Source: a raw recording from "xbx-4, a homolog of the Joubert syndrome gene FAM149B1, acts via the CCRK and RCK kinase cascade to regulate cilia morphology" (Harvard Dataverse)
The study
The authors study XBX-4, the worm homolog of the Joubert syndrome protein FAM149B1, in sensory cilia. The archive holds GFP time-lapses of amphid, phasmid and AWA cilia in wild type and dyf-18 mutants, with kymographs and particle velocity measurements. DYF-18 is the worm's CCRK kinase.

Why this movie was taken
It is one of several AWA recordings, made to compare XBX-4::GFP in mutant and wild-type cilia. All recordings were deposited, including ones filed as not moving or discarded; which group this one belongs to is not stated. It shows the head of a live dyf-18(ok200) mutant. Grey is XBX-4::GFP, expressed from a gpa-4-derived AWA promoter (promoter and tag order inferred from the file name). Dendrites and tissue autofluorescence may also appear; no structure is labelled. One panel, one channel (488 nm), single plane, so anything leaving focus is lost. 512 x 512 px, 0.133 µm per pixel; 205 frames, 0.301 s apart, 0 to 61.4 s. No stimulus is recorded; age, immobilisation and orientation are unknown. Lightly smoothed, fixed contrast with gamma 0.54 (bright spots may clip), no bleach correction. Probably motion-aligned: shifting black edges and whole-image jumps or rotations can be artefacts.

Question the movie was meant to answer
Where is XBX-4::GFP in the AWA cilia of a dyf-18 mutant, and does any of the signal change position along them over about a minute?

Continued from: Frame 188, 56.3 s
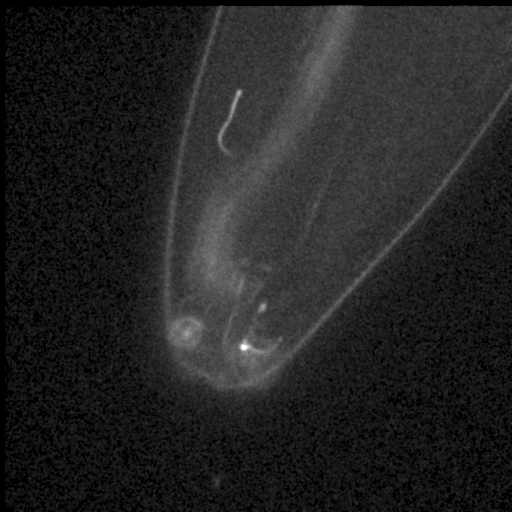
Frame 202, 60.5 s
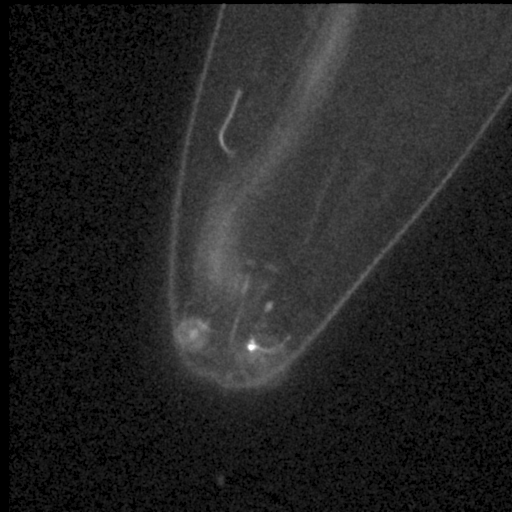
XBX-4 stays where it is along the nose processes while the worm's nose begins to swing back. The intense spot moves about 1 µm relative to the rod, mostly after 59 s, and about half of this is shared with the image border. The spot, bead and round structure keep their spacing, but after about 59.5 s the lines between them turn by 1-2° and the cuticle by nearly 3°. The movement is in the same sense as the return after the first large swing, so the nose is probably starting to relax from the withdrawn pose it reached near 55 s.

The bead remains about 6 µm from the spot for 4.2 s, enough for typical motor cargo to cover most of that gap. Its dotted link weakens without a dot that can be followed. A short spur of XBX-4 becomes clear on the spot's bead-facing side by 58.4 s and stays attached, modestly supporting a process there. The hook's shaft looks straighter and its bend lies out of focus, so slow runs like the earlier ones could not be followed there. The rod's knob dims as its curl brightens without a travelling peak; tilt is likelier than transfer.

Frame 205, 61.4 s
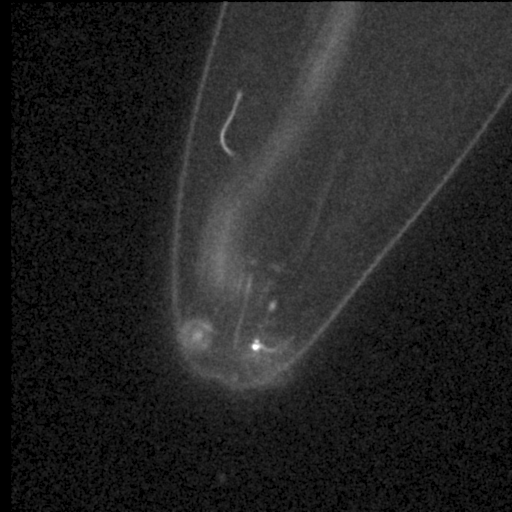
The nose continues to swing back and probably tilts slightly through focus again as the recording ends, and XBX-4 shows no clear transport. Against the still speck outside the worm, the spot moves nearly 0.4 µm in 0.9 s and the nose structures turn by a further 1-2°, so much of its shift is real tissue movement. The arc loses most of its far half by 60.8 s, leaving a stub at the intense spot. Retraction would need several µm/s and no particle runs inward, so the arc is more likely leaving the plane, the reverse of its appearance near 54 s.

Other processes sharpen together: the dendrite-like trace reaches about 2 µm farther noseward, the hook's upper shaft appears doubled, and the dotted link to the bead returns. The doubling, seen before at 51 s, could be two neighbouring processes or branches. The spur on the spot resolves into a small point but stays about 0.7 µm away, so it is not departing cargo. The bead remains about 6 µm off, and the rod stays labelled throughout.

At 0.9 s this is a weak test of transport, and which processes are AWA cilia is still not proven.

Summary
AWA neurons normally detect odours through branched cilia at the nose, which intraflagellar transport builds and maintains. In other work, losing DYF-18 or DYF-5 elongates cilia and alters the complex AWA cilium (PMC9391949). In this dyf-18 mutant, XBX-4::GFP labels a 9-10 µm rod set back from the nose, and a roughly 12 µm hooked process that curls beneath an intense spot in the nose.

Most of the label keeps its place for 61.4 s, but a small part travels slowly along the hook toward the spot. Meanwhile the tissue flexes. The nose interior swings aside by about 2 µm at 22.6-25 s and returns by 32 s; a slower second swing runs from about 44 to 53 s and is reversing from 59.5 s. The rod bends more as it slides noseward (14 and 45 s) and opens as it slides back (37 and 50-52 s), with little change in length. An arc attached to the spot appears at about 54 s and mostly disappears by 60.8 s, probably by tilting through focus. The 25 µm leaps at 14.4, 28.6, 56.0 and 56.3 s are alignment errors in which the hook is mistaken for the rod.

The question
XBX-4 is found along the whole rod, the hook, the intense spot and a bead about 6 µm behind it. Some of it does change position. One peak moves about 8 µm along the hook, from the upper shaft at about 13 s to just short of the spot at 29.5 s, at 0.5 µm/s. A second, less certain one crosses the bend at about 36-41 s at a similar speed. None ran the other way. The first began while the nose was nearly still and kept its pace through a swing that reversed, so tilt is an unlikely cause. This fits slow intraflagellar transport. Another dyf-18 recording shows similar runs, 0.3-0.5 µm/s, away from the bright base around a hooked AWA cilium.

No peak was found in the rod, where a moving peak a quarter as bright as the rod would have been detected at most times, or in the arc or bead link. The bead stayed 5.9-6.2 µm from the spot throughout. The rod was out of view from 14.4 to 28.3 s and at 56.0 s, and the hook's bend was out of focus after about 55 s. XBX-4 transport evidently can continue without DYF-18, but this movie cannot say whether its speed or frequency is altered.

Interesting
1. Both runs in the hook go toward the spot. The spot could be a ciliary tip, kink or branch point where XBX-4 gathers, with the base near the upper shaft; hook, arc and a dotted link toward the bead converge there (55.7-61.4 s). Confidence in the first run is high, in this polarity moderate. A transition-zone marker, a co-labelled transport protein and photobleaching of the spot would test it.

2. The rod lies about 30 µm behind the nose, whereas amphid channel cilia begin 9-13 µm behind it (PMC3965213). It could be a misplaced AWA cilium, an ectopic branch, or a labelled structure in another cell. Confidence in its position is high, in its identity low. Co-labelling AWA membrane and a base marker in several mutants and wild types would distinguish these.

3. The rod repeatedly buckles and straightens at nearly constant length, suggesting a flexible structure loaded by surrounding tissue. Confidence is moderate, because tilt contributes. Volumetric imaging alongside muscle or pharyngeal activity, with and without paralysis, would test it.

